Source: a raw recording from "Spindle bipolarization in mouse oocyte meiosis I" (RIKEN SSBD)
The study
The authors ask what gives the spindle two poles in mouse oocytes, which lack centrosomes, and whether kinetochores and their component Ndc80 have a part in it. They film control oocytes, oocytes in which Zp3-Cre deletes the floxed Ndc80 gene, and deleted oocytes given Ndc80 back.

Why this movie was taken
It is one recording of many, not chosen for what it shows, from the add-back group: an Ndc80f/f Zp3-Cre oocyte expressing full-length Ndc80 (Ndc80-WT), monitored for spindle formation. Left panel: confocal fluorescence, maximum projection of 11 planes 4 µm apart; green is probably EGFP-Map4 (microtubules), magenta H2B-mCherry (chromosomes). Right panel: transmitted light, middle plane only. Field 53 µm, 0.119 µm per pixel; 148 frames about 4.99 min apart, 0 to 733.6 min. The stage at time 0 is not recorded and no treatment during filming is stated. Limits: 34 frames are missing and black; whole-field jumps are probably microscope re-centring; images are smoothed, gamma 0.8, with fixed contrast per channel for this movie alone; bleaching is uncorrected; projection hides depth.

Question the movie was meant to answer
In an Ndc80-deleted oocyte supplied with full-length Ndc80, how do microtubules and chromosomes become arranged over time, and what spindle shape, if any, results?

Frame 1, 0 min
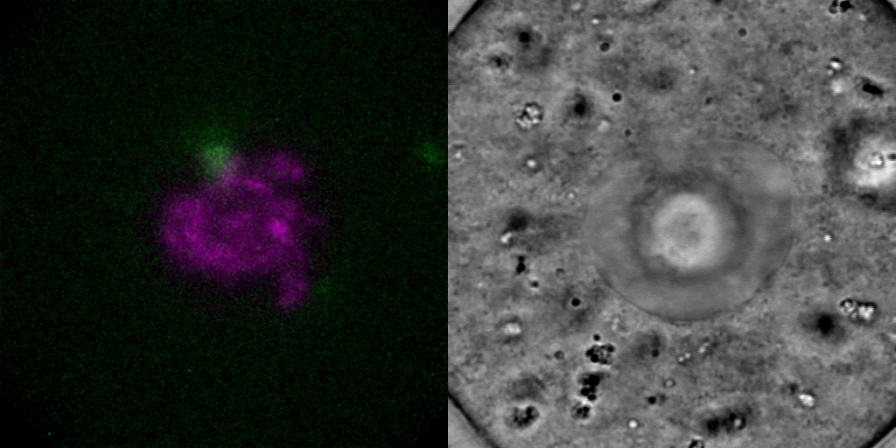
This fully grown mouse oocyte is still in prophase I, with its germinal vesicle (nucleus) intact: transmitted light shows a smooth nuclear boundary about 25 µm across enclosing one large nucleolus. H2B-mCherry shows chromatin wrapped around the nucleolus, with a few lobes reaching into the nucleoplasm, resembling the "surrounded nucleolus" state that in other work marks oocytes competent to resume meiosis. Chromosomes have not condensed into separate bivalents.

Microtubules, probably reported by EGFP-Map4, are sparse. The main focus lies beside the chromatin, apparently near the nuclear envelope, and is probably a microtubule-organizing centre (MTOC); projection hides its exact depth. Fainter foci lie elsewhere, and no spindle exists.

Mouse oocytes lack centriole-containing centrosomes. From other work, after nuclear envelope breakdown, MTOCs fragment and microtubules grow around the chromosomes into a ball, which motors and crosslinkers elongate while MTOCs are sorted to two poles. Kinetochores bind microtubules through the Ndc80 complex, but whether they also help create bipolarity is the question here. This oocyte's own Ndc80 gene was deleted and full-length Ndc80 supplied, so a bipolar spindle would be consistent with rescue, though one cell without its controls cannot prove it.

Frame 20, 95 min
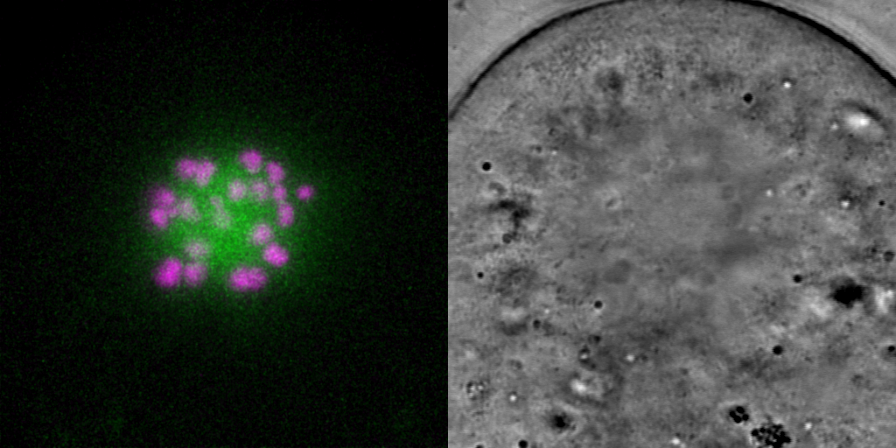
The oocyte has resumed meiosis I and built a microtubule ball around its chromosomes, without poles yet. The germinal vesicle still shows at 10 min, but by 20 min its boundary is gone and the chromatin has compacted into an irregular clump, beside which the main microtubule focus has enlarged, with smaller foci nearby. Cdk1 activation probably drives both envelope breakdown and condensation.

By 50 min microtubules spread among separate condensed chromosomes, probably through MTOC fragmentation plus chromatin-stimulated (Ran-GTP) assembly. One chromosome, 1–3 µm off the clump at 30–40 min, drifts out to about 6–7 µm by 60 min, then returns to the edge of the mass by 75–80 min, presumably captured and transported along microtubules.

Meanwhile the others move outward from the clump, and by 95 min many line the edge of a roughly round array about 19 µm across, with dimmer ones projected over its interior. In other work, chromosome arms are pushed to the ball's surface, probably by chromokinesins, before a belt forms. This stage therefore does not yet test whether restored Ndc80 supports bipolarity.

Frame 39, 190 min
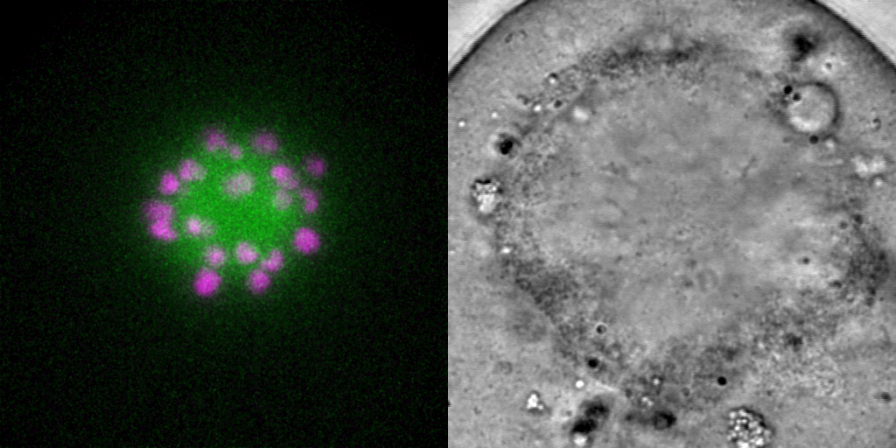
The oocyte keeps and modestly strengthens its microtubule ball without resolving two poles. EGFP-Map4 signal becomes fuller by about 125 min, then changes little, while the chromosome-bounded array grows from roughly 19 to 21 µm across. Sustained nucleation and stabilization probably outpace the sorting needed to elongate it.

Chromosomes remain mostly at the rim, and fewer overlie the middle by 190 min, leaving a rough ring. This fits continued outward pushing and perhaps an early prometaphase belt seen end-on. If so, poles could lie along the viewing axis, hidden by projection, so a round outline does not prove apolarity or failure of restored Ndc80.

Meanwhile the cytoplasm reorganizes: granular material gathers into an increasingly distinct shell around a smoother zone some 35–40 µm wide, larger than the ball itself. These are probably mitochondria and other membranes, which in other oocyte work gather around the forming spindle partly by dynein transport along microtubules.

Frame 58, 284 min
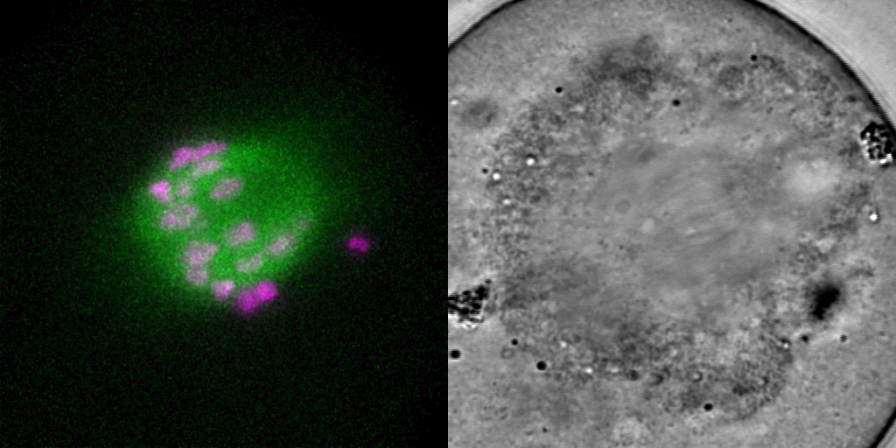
The oocyte is converting its microtubule ball into an axial spindle, although two focused poles are not yet resolved. The chromosome ring, still round at 220 min, narrows to an ellipse by 240 min while EGFP-Map4 signal bulges beyond it on one side, then becomes an oblique band with signal on both sides, unevenly so. This strengthens the earlier idea of a belt seen end-on: the assembly has probably tilted, so part of the apparent elongation is a change of view.

By 269–284 min several chromosomes look stretched across the belt, and transmitted light shows faint striations in a similar direction. Bivalents are probably being pulled between opposing microtubule bundles, which would fit kinetochore attachment supported by restored Ndc80, but attachments themselves are not visible. The microtubule mass has lengthened from about 22 to 26 µm yet remains about 20 µm broad, as sorting and sliding probably continue.

One chromosome sits apart from about 200 min, shifting between roughly 1 and 5 µm from the microtubule mass without clearly rejoining by 284 min. It may lack stable biorientation or lie near a pole; tilt and projection could exaggerate its movement.

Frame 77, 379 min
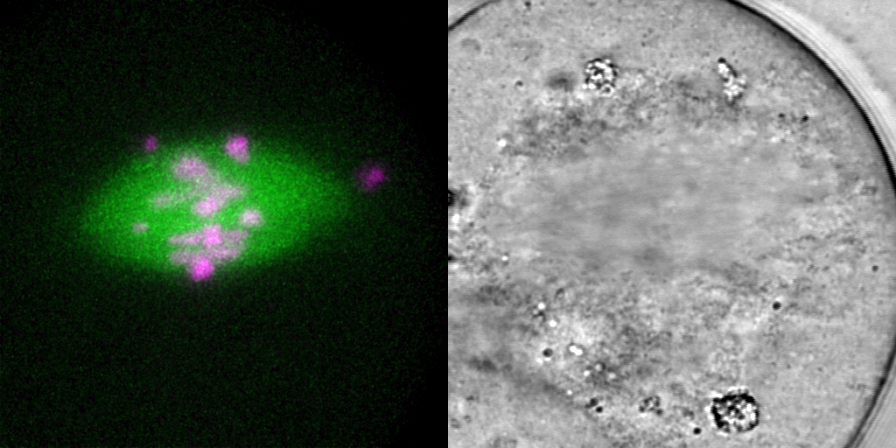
The oocyte has now built a bipolar spindle, with a main chromosome band between two tapering microtubule ends. EGFP-Map4 signal lengthens along one axis from about 26 to 31 µm while narrowing from about 20 to 17 µm. That combination shows real remodelling as well as the change of view suggested earlier. Kinesin-5 sliding and MTOC sorting probably drive it, and in other mouse oocyte work Ndc80 helps by recruiting the antiparallel crosslinker PRC1 to kinetochores (PMC12214816), though the ends here lack bright polar foci. The axis also turns, mostly between 329 and 354 min, by spindle or whole-oocyte rotation, and the smooth zone inside the organelle shell elongates with it.

Chromosomes loosen before they align: their axial spread rises from about 12 µm at 314 min to 15–17 µm at 329–354 min, then falls to about 10 µm by 379 min as a midzone band forms, many stretched along the spindle axis. This fits tension on bivalents held by kinetochores with restored Ndc80, and bipolarity fits rescue. Alignment remains incomplete. The outlier noted earlier reaches the spindle edge by 314 min; a body there then slides along the flank to the nearer pole and lies beyond it by 364–379 min, so it is probably the same chromosome. Another stands off the flank in the opposite spindle half at about 329–364 min and then returns. Unstable attachments probably explain these excursions.

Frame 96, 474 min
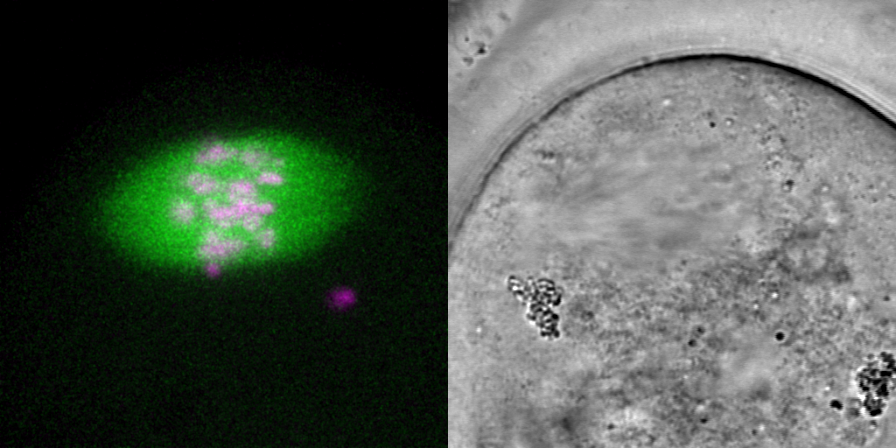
The spindle holds its bipolar form at a steady state, about 32 µm long and 16 µm wide, with growth and sliding now probably balanced. The axis rocks around 429 min without losing either end, evidence that restored Ndc80 accompanies a stable bipolar state rather than a passing one.

Most chromosomes now gather around the midzone. They are staggered along the axis at 394–429 min and more tightly banded by 444 min, many stretched lengthwise as expected of bioriented bivalents. Individual ones still wander off the band, so no sharp metaphase plate or anaphase has appeared. One chromosome stays outside throughout, first beyond one pole, then off-axis by 444 min, with no visible microtubule link. It probably lacks productive attachment, and could keep the spindle checkpoint active.

The pole opposite this outlier now lies within roughly 8 µm of the cortex, with granular organelles mostly on the spindle's inner side. Actin-driven migration may have begun, although oocyte rotation could contribute.

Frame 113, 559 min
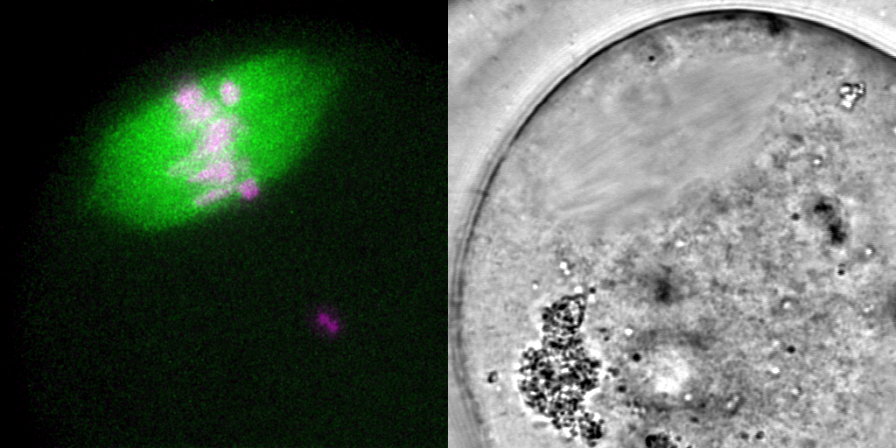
The oocyte remains in meiosis I with a stable bipolar spindle, still about 31–32 µm long and 16 µm wide. It draws most chromosomes into a tighter midzone band without entering anaphase. Two chromosomes sit toward one pole at 504 min, but the band is compact by 544 min, with bivalents stretched along the spindle axis. This fits chromosome congression and biorientation supported by restored Ndc80. Alignment then slips: by 559 min the band is bent, one chromosome is displaced toward a pole and another sits on the flank.

The outlier passes along the spindle's inner flank about 4–6 µm away until 519 min, swings out to about 9 µm at 524–539 min and is back at 5 µm by 544 min. It then leaves steadily, 12 µm away at 549 min and 17 µm at 559 min, about 0.8 µm/min and probably the same chromosome throughout. With no visible microtubule link, cytoplasmic flow probably carries it. Its kinetochores could feed the checkpoint, although in other oocyte work a few misaligned chromosomes seldom hold back division (PMC3898714).

The spindle's outer flank approaches the cortex from roughly 9 to 5 µm, mostly by 504–519 min, so it now lies roughly parallel to the cortex. This supports migration, though not clearly the pole-first approach suggested earlier; projection and oocyte rotation may contribute.

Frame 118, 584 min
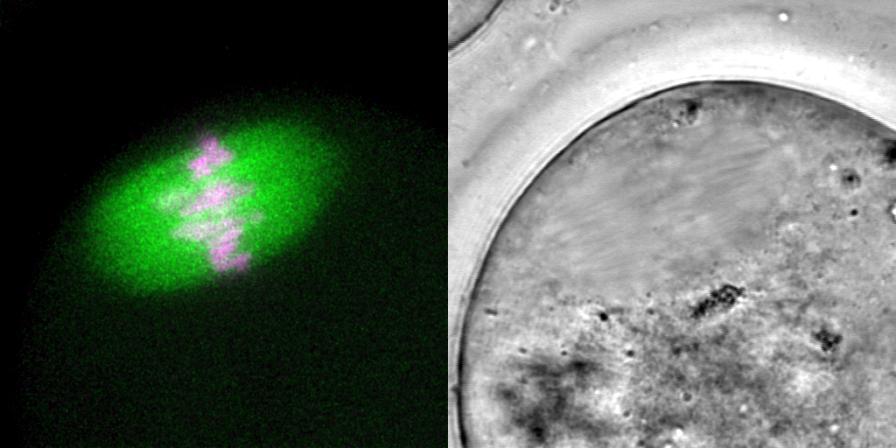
The oocyte stays in meiosis I and regathers its stray spindle chromosomes into a midzone band, without a visible split into two anaphase sets. By 564 min the chromosome that had slipped poleward and the one on the flank lie closer to their neighbours, making a narrower, straighter band. By 584 min both edges are incorporated, but the middle of the band has spread along the axis to roughly 10 µm, as drawn-out, staggered bivalents. Opposing kinetochore pulling probably stretches them, consistent with working Ndc80, although overlap and tilt could exaggerate their length.

The distant chromosome moves about 3 µm farther from the spindle between 559 and 564 min, and is out of view by 584 min. Cytoplasmic flow or oocyte rotation probably carried it outside the imaged volume; its disappearance does not show that it rejoined.

The spindle remains about 32 µm long and 16 µm wide, roughly parallel to the cortex and still about 5 µm away, so its approach has probably paused.

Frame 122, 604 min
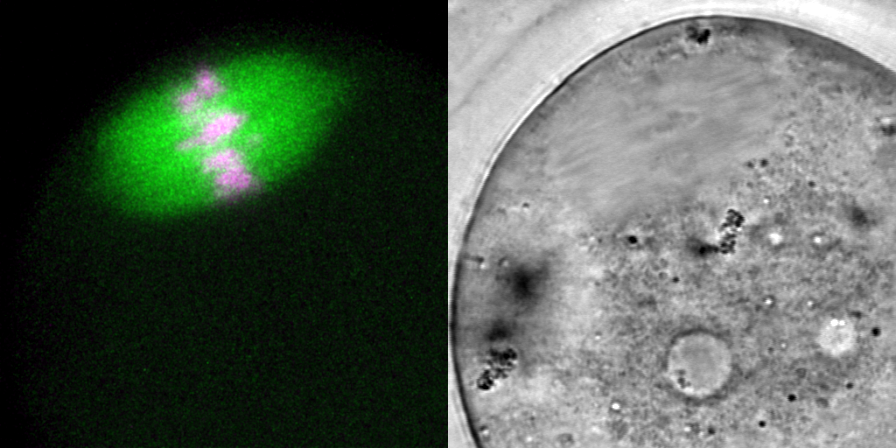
The oocyte is still in meiosis I, with a stable bipolar spindle (about 32 by 16 µm) that tightens its chromosome band without entering anaphase. The bivalents spread along the axis at 584 min draw toward the midzone, mainly by 594–599 min. By 604 min most H2B-mCherry signal lies in a narrower oblique band of three clusters, with faint extensions from the central one. Balanced pulling through opposing kinetochores probably recentres them, consistent with working Ndc80, though tilt and overlap could contribute.

Alignment still fluctuates: a small chromatin body lies slightly poleward on the inner flank at 589 and 599 min but is not distinct at 604 min. It may be a weakly attached chromosome or part of a stretched bivalent.

The distant chromosome has not reappeared, so its fate remains unknown; if unattached, it could keep the checkpoint active. The spindle stays roughly parallel to the cortex, about 4–5 µm away, supporting the suggested pause in migration.

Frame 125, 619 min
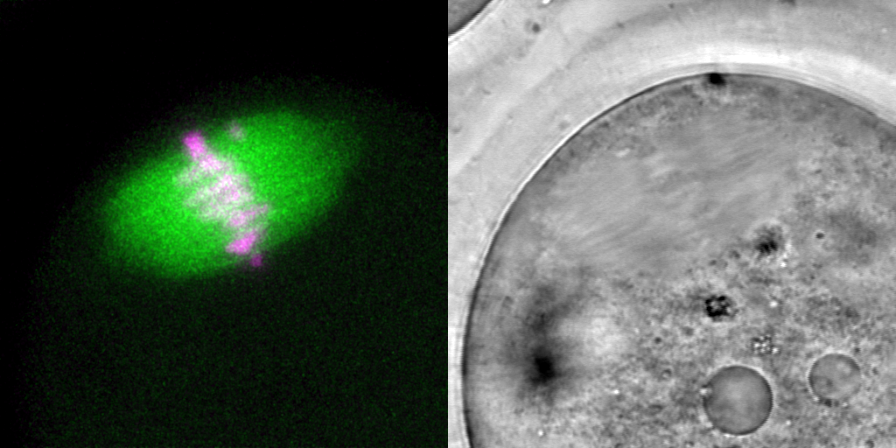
The oocyte still holds its meiosis I spindle at metaphase-like balance, with two poles and no anaphase. At 609 min H2B-mCherry still shows separate clusters, some drawn out along the spindle axis. By 619 min they form a more continuous band across the spindle's roughly 16 µm width, with compact chromosomes at both edges and streaked ones inside. Bivalents are probably still being pulled and recentred from both sides, as expected with restored Ndc80, but a roll of the spindle about its long axis could also spread overlapping chromosomes into view.

Alignment remains imperfect. By 619 min a faint chromatin body appears on the cortical flank, about 5 µm poleward of the band's outer end, and a small one lies at the inner edge. The faint body may be a poorly attached chromosome or part of a bivalent lying deeper; it is less likely to be the missing outlier, which was last seen far away on the opposite, inner side.

The spindle stays roughly parallel to the cortex and about 5 µm away, so migration has not visibly resumed.

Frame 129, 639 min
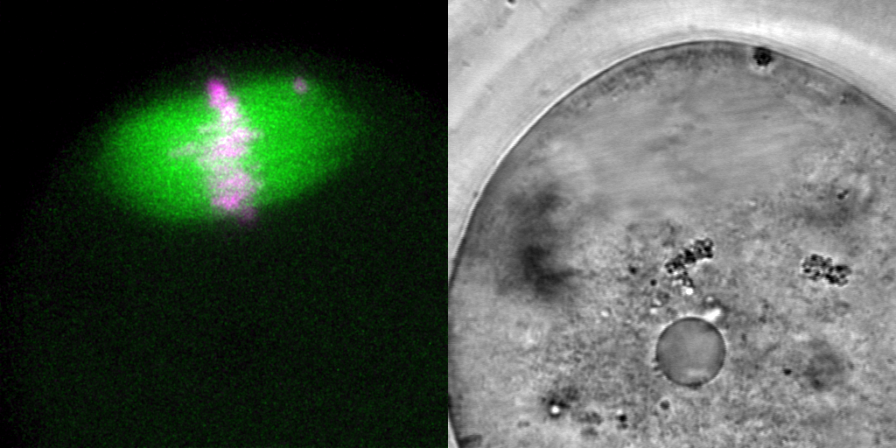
The oocyte's meiosis I spindle keeps its two poles and pulls its bivalents apart lengthwise without separating them. At 624-629 min H2B-mCherry resolves into several axial streaks, some as paired masses side by side, and the band widens to roughly 10-11 µm. By 639 min most of it is back to about 6-7 µm, with one thin streak still pointing toward a pole. Anaphase sets should keep separating, so this is more likely bivalents oscillating under balanced kinetochore tension, as expected with restored Ndc80; spindle roll could also reveal overlapping chromosomes.

Alignment remains incomplete. A faint body lies beside the band's cortical end at 624 min, is not distinct at 629 min, and one appears about 10 µm poleward by 639 min. This may be one weakly attached chromosome moving along the flank, though the gap leaves its identity open. Such a chromosome could contribute to checkpoint signalling.

The spindle stays near the cortex, about 4-5 µm away, with no clear advance.

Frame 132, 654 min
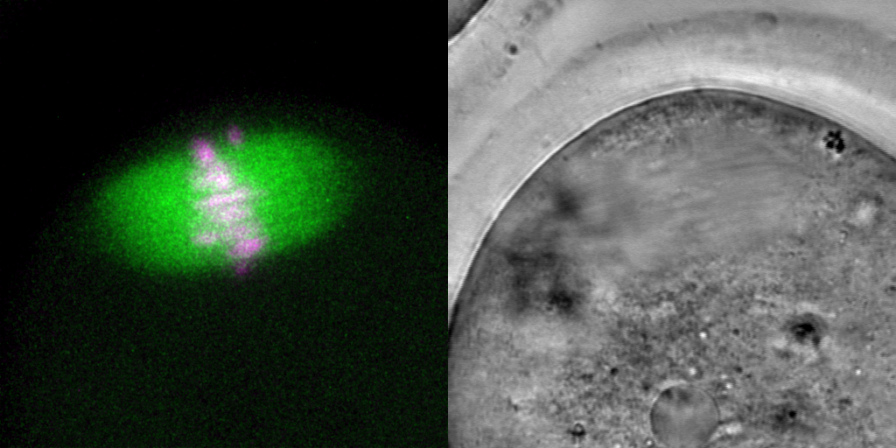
The oocyte stays in metaphase-like meiosis I while a stray chromosome on the spindle's cortical flank moves back toward the band. This small body lies about 10 µm poleward of the band's cortical end at 639 min, then about 7.5 µm at 644, 5 at 649 and 4.5 at 654, so the approach is slowing. Such directed movement fits late congression, probably by lateral microtubule transport, although spindle roll could contribute.

Within the band, bivalents are drawn out as parallel axial streaks, widest at 649 min (about 12 µm) and more compact by 654 min. No separating sets appear, so balanced kinetochore pulling remains likely, consistent with functional restored Ndc80.

A dim H2B-mCherry body appears in the inner cytoplasm, very faint at 644 min and clearer at 649 min, roughly 36–40 µm from the spindle centre. It could be the lost outlier, lying near the limit of the imaged depth; the flank chromosome is visible at the same time, so the two are separate bodies. The spindle stays about 31 by 16 µm and 5 µm from the cortex.

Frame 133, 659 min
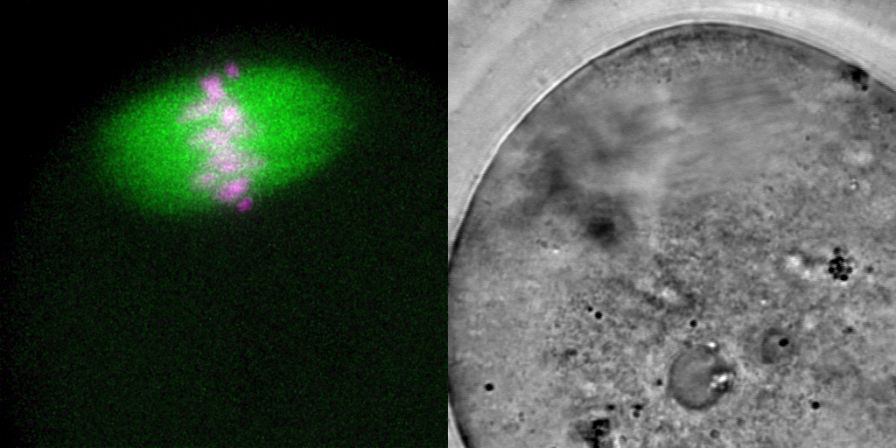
The oocyte stays in metaphase-like meiosis I, and the stray chromosome on the spindle's cortical flank continues back toward the band. Its distance from the band's cortical end falls from about 4.5 to 3 µm, extending the approach seen since 639 min and supporting slow late congression. It still lies at the spindle's edge, where it probably has few end-on kinetochore attachments. The small inner-edge body, now more distinct, also remains outside the main band, so alignment is incomplete at both edges.

Within the band, bivalents shift their stretch rather than separate: the sharp central streak at 654 min fades, while one near the cortical end now points toward the opposite pole from the flank chromosome. The band stays about 9–10 µm wide, with no two sets. Uneven, fluctuating kinetochore pulling probably causes this, consistent with functional restored Ndc80, though spindle roll could contribute. The spindle holds its two poles, roughly 31 µm length and 5 µm distance from the cortex.

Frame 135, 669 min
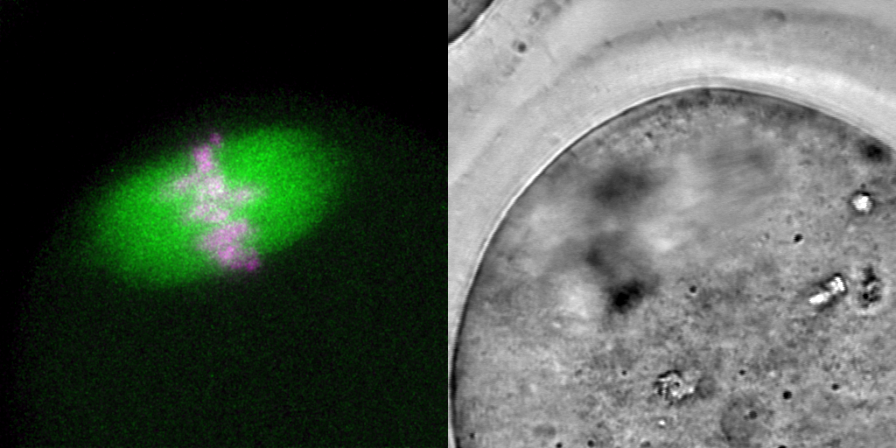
The oocyte remains in metaphase-like meiosis I, and both stray bodies at the spindle's edges settle nearer the ends of the chromosome band. The one on the cortical flank stops closing in, at about 2.5–3 µm from its neighbour, but lies more nearly in line with the band. By 669 min the inner-edge body touches it. Late congression has probably almost reached the midzone, although these chromosomes need not be bioriented.

Inside the band, bivalents are again drawn out along the spindle axis. Streaks become distinct at 664 min, one about 9 µm long, and by 669 min staggered extensions reach toward both poles across roughly 12 µm. They still share one band, which fits uneven but balanced kinetochore pulling with restored Ndc80 rather than anaphase.

A dim H2B-mCherry body reappears at 664 min, about 37 µm from the spindle, when the field reaches inward. This repeat sighting strengthens the idea that the lost outlier persists unattached there, perhaps contributing to checkpoint signalling; an autofluorescent inclusion remains possible.

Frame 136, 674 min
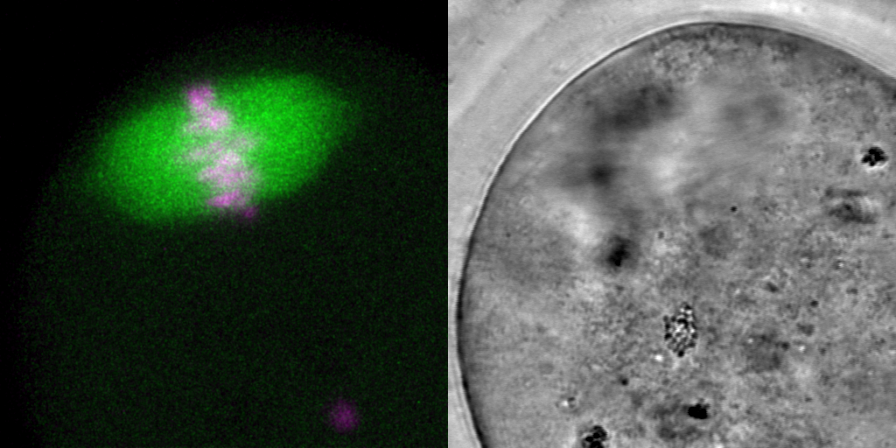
The oocyte remains in metaphase-like meiosis I, with the stray chromosome on the cortical flank now joined to the end of the band. At 669 min it sat about 2.5–3 µm from its neighbour, but the two now form one two-lobed mass. This probably completes its late congression, although slight spindle roll could overlap them and biorientation is unproven. The inner-edge body still only touches the band.

Inside, the bivalents remain drawn out as staggered axial streaks, but their spread eases from about 12 to 11 µm without separate sets. This again fits fluctuating, balanced kinetochore pulling with restored Ndc80.

The distant H2B-mCherry body returns, clearly brighter than before, roughly 35 µm from the spindle's centre. It is compact, about 3–4 µm across, with no visible EGFP-Map4 array around it, strengthening the case for a persistently unattached chromosome. The spindle stays about 31 µm long and near the cortex.

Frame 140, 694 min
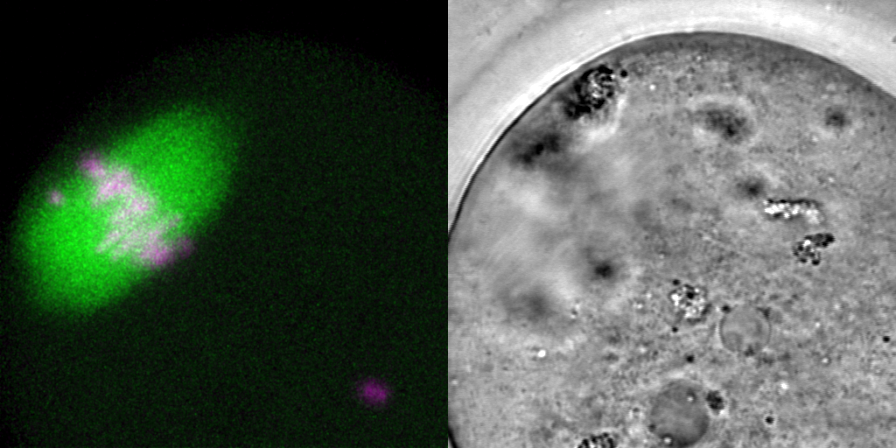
The oocyte remains in metaphase-like meiosis I, and its band loses and recaptures individual bivalents instead of dividing. By 679 min one streak, about 4–5 µm long, lies roughly 7 µm from the band's centre toward one pole. It is nearer at 689 min and no longer separate by 694 min, when an axial streak projects from the band there. Its lengthwise stretch fits unequal pulling through kinetochores, probably followed by recentring, as expected with restored Ndc80; spindle roll could add to this.

At 694 min a small body newly appears on the cortical flank in that same spindle half, about 6 µm from the band's end. The chromosome that joined the band at 674 min came from the other half, so if this is the same one it has crossed the midzone toward the opposite pole rather than slipped back. A neighbour leaving the band is equally possible, because neither is separately visible from 679 to 689 min.

The spindle axis and the distant chromosome turn together by about 25–30°, staying 35–37 µm apart, so the whole oocyte probably rotated. The distant body looks two-lobed at 689 min, as a bivalent might, and remains without visible microtubules.

